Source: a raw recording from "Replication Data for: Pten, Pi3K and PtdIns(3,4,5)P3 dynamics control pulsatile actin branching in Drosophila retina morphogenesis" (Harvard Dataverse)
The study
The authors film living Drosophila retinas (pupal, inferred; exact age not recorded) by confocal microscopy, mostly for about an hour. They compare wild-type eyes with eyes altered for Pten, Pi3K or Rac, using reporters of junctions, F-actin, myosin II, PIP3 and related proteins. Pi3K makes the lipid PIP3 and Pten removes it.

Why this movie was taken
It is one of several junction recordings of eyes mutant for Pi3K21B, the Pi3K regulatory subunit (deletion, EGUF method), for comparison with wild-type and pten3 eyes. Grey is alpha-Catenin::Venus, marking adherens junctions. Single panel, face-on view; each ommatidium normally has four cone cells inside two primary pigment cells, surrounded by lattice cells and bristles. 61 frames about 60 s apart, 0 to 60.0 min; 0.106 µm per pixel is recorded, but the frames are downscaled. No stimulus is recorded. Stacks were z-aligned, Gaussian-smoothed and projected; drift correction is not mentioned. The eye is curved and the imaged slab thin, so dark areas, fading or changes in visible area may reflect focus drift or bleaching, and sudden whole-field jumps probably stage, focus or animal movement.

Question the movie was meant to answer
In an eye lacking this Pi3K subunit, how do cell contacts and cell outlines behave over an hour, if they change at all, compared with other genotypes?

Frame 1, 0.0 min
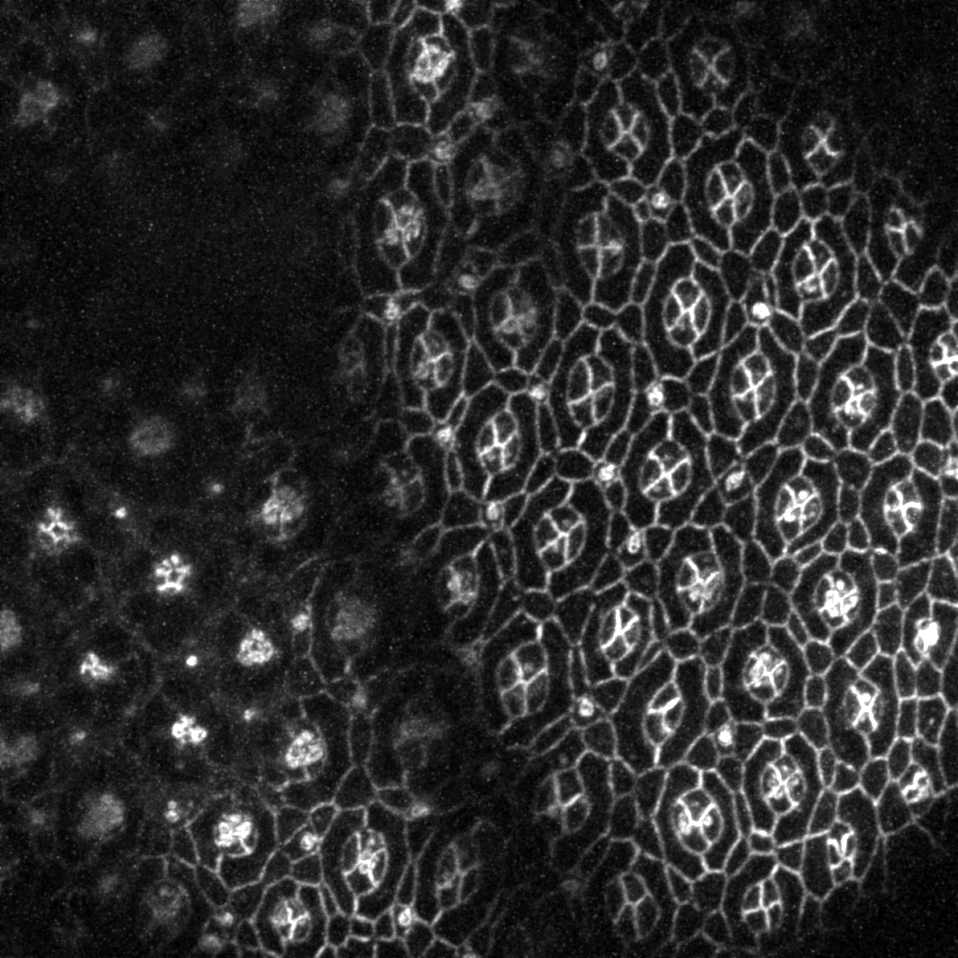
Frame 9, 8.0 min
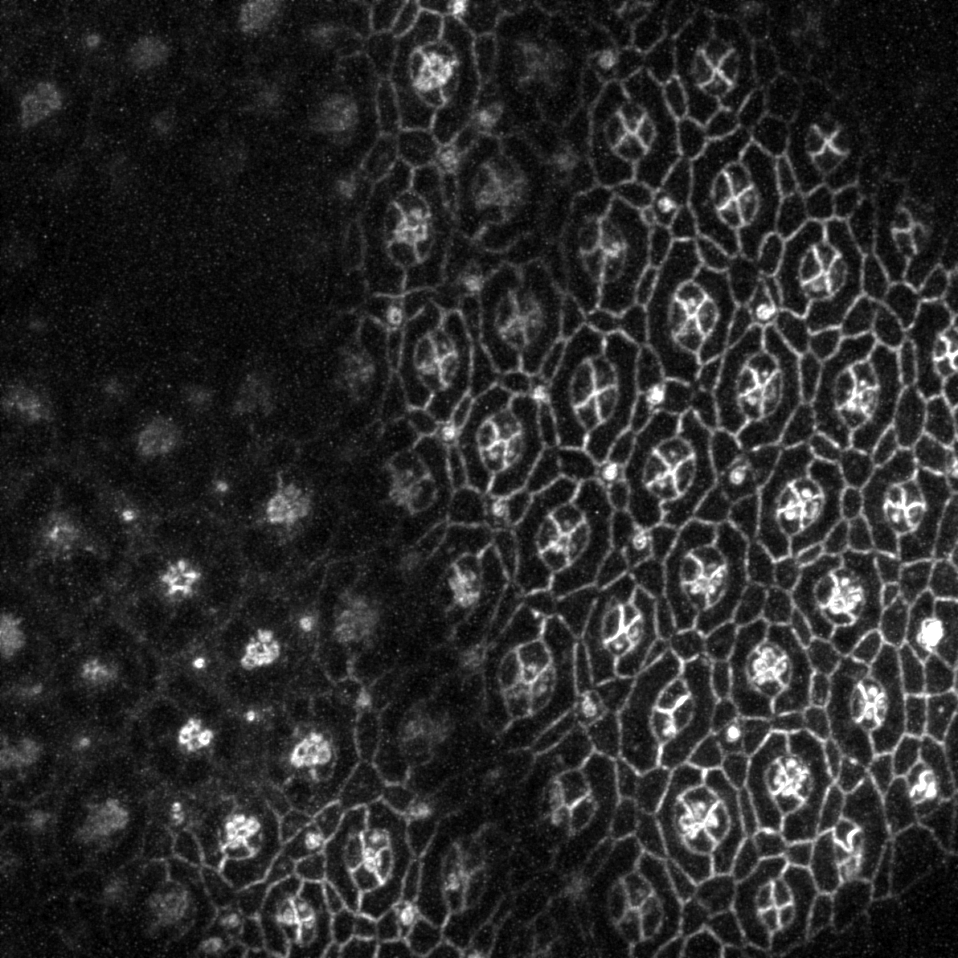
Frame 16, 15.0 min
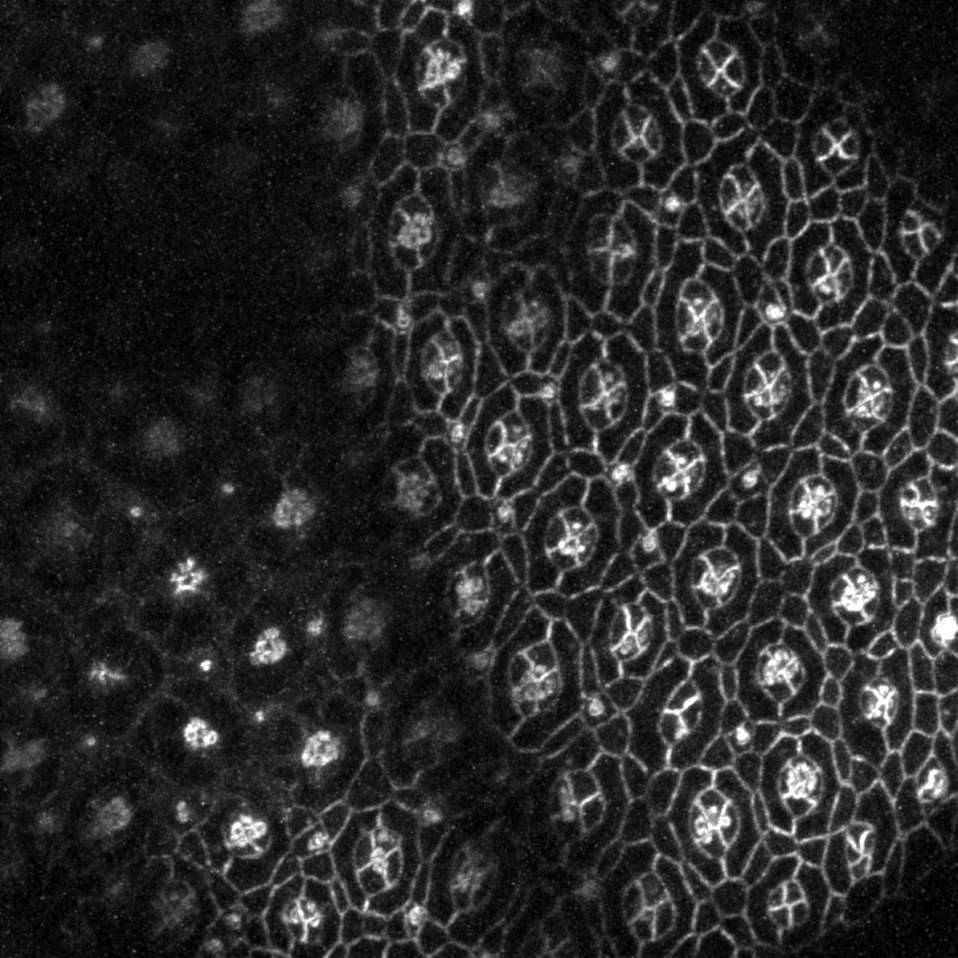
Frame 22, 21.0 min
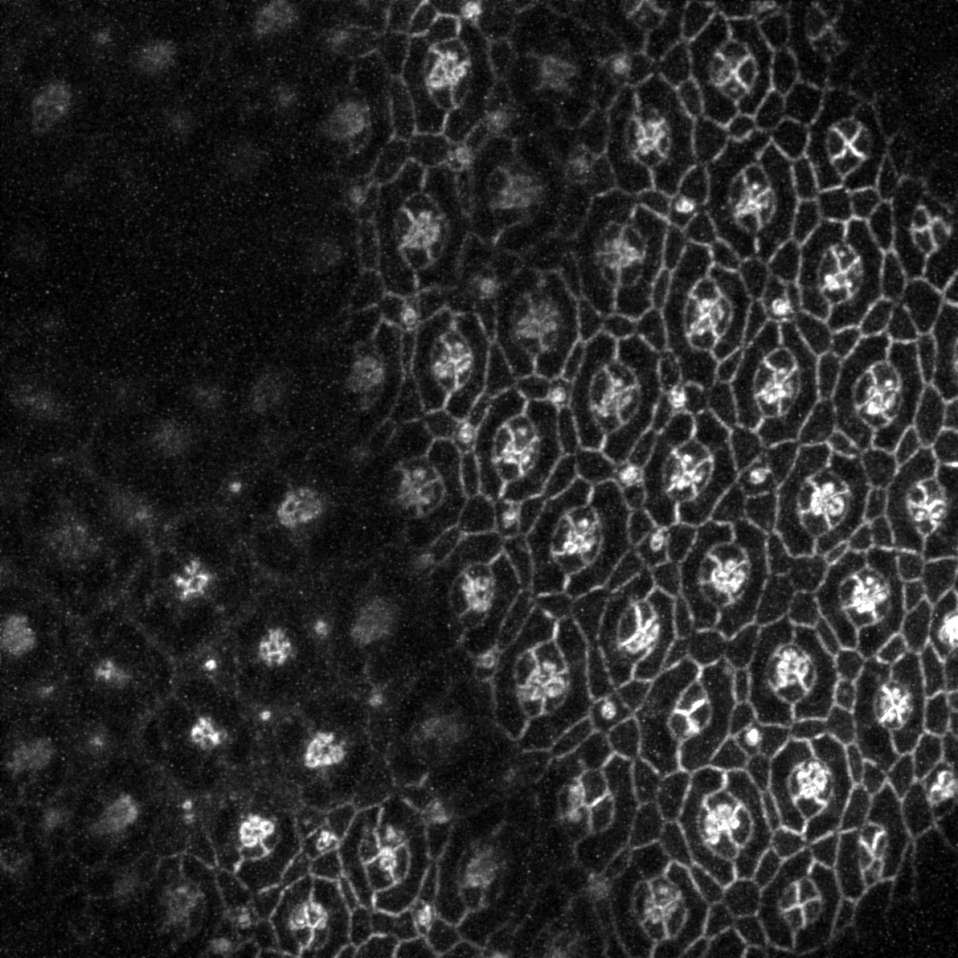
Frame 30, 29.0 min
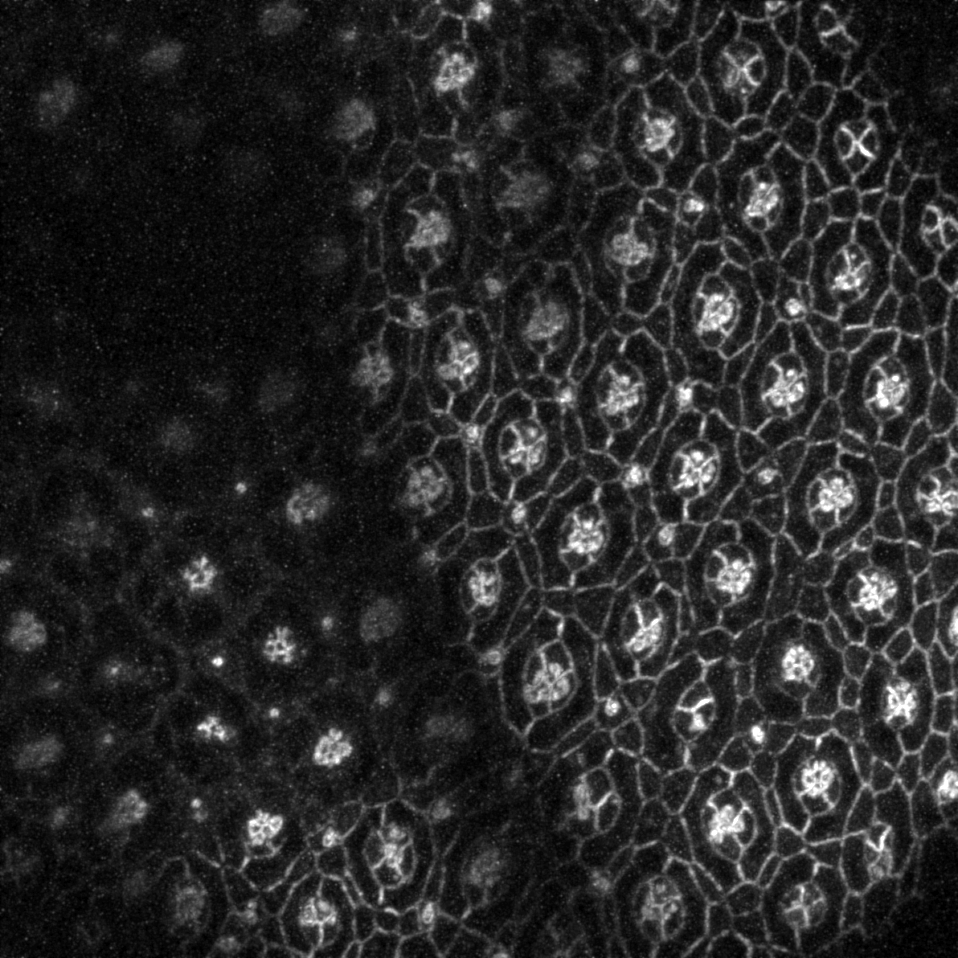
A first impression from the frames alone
The Y-shaped ommatidium never shows a photoreceptor-like rosette, although its neighbours do. Seen: neighbouring ommatidia become covered by lobed rosettes between about 10 and 40 min. This ommatidium keeps clean arms all hour, with only one compact diffuse spot beside the lower arm. The notes treat the Y as a possible missing cone cell and the rosettes as an effect of slab depth. A simple depth shift should expose a rosette here too, because neighbours one ommatidium away on several sides show one. Inference: its photoreceptor apices may lie deeper, be displaced to the spot, or be fewer, so cone-cell number and photoreceptor position could be linked defects in one unit. A local dimple in the surface is the main alternative.

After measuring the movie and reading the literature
A three-cone-cell eye unit shows only a knob
In one mutant fly eye, a unit with three instead of four lens-forming cone cells shows only a small off-centre knob for an hour while all eight units around it show a flower-like cluster, but only three of five such three-cone units seen across three eyes lack the flower, so a link between the two is not established.

The link between cone-cell number and photoreceptor position could not be tested directly: there is no z-stack and no cell marker. The indirect test was mixed. Of five Y-like units found by eye in three eyes, three lack a rosette and two have one; among Pi3K21B units it is one of three.

Each fly eye unit normally has four cone cells lying over a cluster of photoreceptors. In these recordings cone-cell contacts appear as crossed arms, and lobed rosettes appear among them as the imaged level shifts. Published work places adherens-junction arches between photoreceptors and the cone cells above, so the rosettes are probably photoreceptor junctions. That identity is inferred.

The observation holds. Segmentation finds three cone cells in the Y unit. It keeps clean arms for the hour, while all eight surrounding units show lobed clusters. Its normalised blob area is half that predicted from its five nearest neighbours at 15-39 min, the lowest ratio of 13 units. The lattice around it is as bright and sharp as elsewhere. The unit is not empty: a knob grows on the lower arm within about ten minutes, persists, and looks two- or three-lobed in averages.

Several measurements limit this. Arms contribute to the blob measure. The Y unit is small, and relative to its cone-cluster area its peak matches K's (0.39 and 0.41). Two four-cone units at the edge of the field also lack full rosettes, and two apparently four-cone neighbours have off-centre clusters.

The projection could have produced the missing rosette: a complete cluster lying below the slab would look the same. Smoothing and my averaging could also blur a few small lobes into a knob. They would not remove a fourth cone-cell outline that lay within the slab. The field is one excerpt per eye, so five units give no rate and no genotype comparison. No clear Y unit was seen in the wild-type alpha-Catenin movie or a third Pi3K21B eye; the second pten3 eye was ambiguous and not counted.

The best reading is a malformed unit with three cone cells and a small or displaced photoreceptor cluster (about 45%), barely ahead of a complete cluster lying deeper (about 40%). The nearest paper opened shows that cone-cell number can change in a mutant, there upwards, and that cone cells join after the photoreceptor precluster, so a shared early fault is plausible but untested. The source paper was not available; its record does not mention this.

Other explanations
1. A complete photoreceptor cluster lying deeper (deeper cluster, dimple or tilt). About 40%. For: rosette visibility follows the imaged level; K's rosette comes and goes, and N and J lack one; a dark fold nearby shows the surface is uneven. Against: Y's lattice is as bright and sharp as elsewhere, and C and D, nearer the fold, show clusters. Lattice sharpness does not measure the depth of the photoreceptors, so this is not excluded.

2. A fourth cone cell just out of the slab. About 5%. For: the slab is thin. Against: the pigment-cell ring closes on three cells in sampled frames and in averages covering 0-59 min.

3. Artefact of display, drift, bleaching or saturation. About 2%. Against: neighbours in the same frames differ and the measure is normalised locally.

4. The knob is a vesicle, debris or part of a dying cell. About 15%, overlapping the others because it concerns only the knob. For: lobes are blurred. Against: it persists about 50 min under one arm.

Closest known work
Nearest opened: PMC3914906 (passages read). Same: cone-cell number changes in a mutant eye, and cone cells are recruited after the photoreceptor precluster. Differs: Bar loss gives extra, not missing, cone cells. What is left as new is small: one three-cone Pi3K21B unit without a lobed rosette, and two Y-like units of the same genotype with one.

PMC12167501 (passages read). Same: photoreceptors lie under four cone cells and join them through adherens-junction arches, which supports the reading of the rosettes. Differs: late pupal and adult eyes; no three-cone unit in the passages read.

Not opened, abstracts only: PMC5443664 (N-cadherin and tension shape cone cells), PMC4161320 (InR/mTOR controls timing of neuronal differentiation in the eye), PMC12851592 (kayak ommatidia lack photoreceptors).

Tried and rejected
First crop centres were about 20 px too low; corrected in a check, and no conclusion rests on a check. The simple bright-area measure is only supporting, because arms count towards it. Watershed counts for B, C, D and N were not used. Uniform focus shift was rejected because units on all sides differ from Y. A rule 'three cones means no rosette' was rejected by Pi3K21B movie_3. Dividing blob area by cluster area removes the difference between Y and K and is reported as evidence against. Pten3 movie_5 units were left out as ambiguous; counting the one with a partial rosette would weaken the link further.

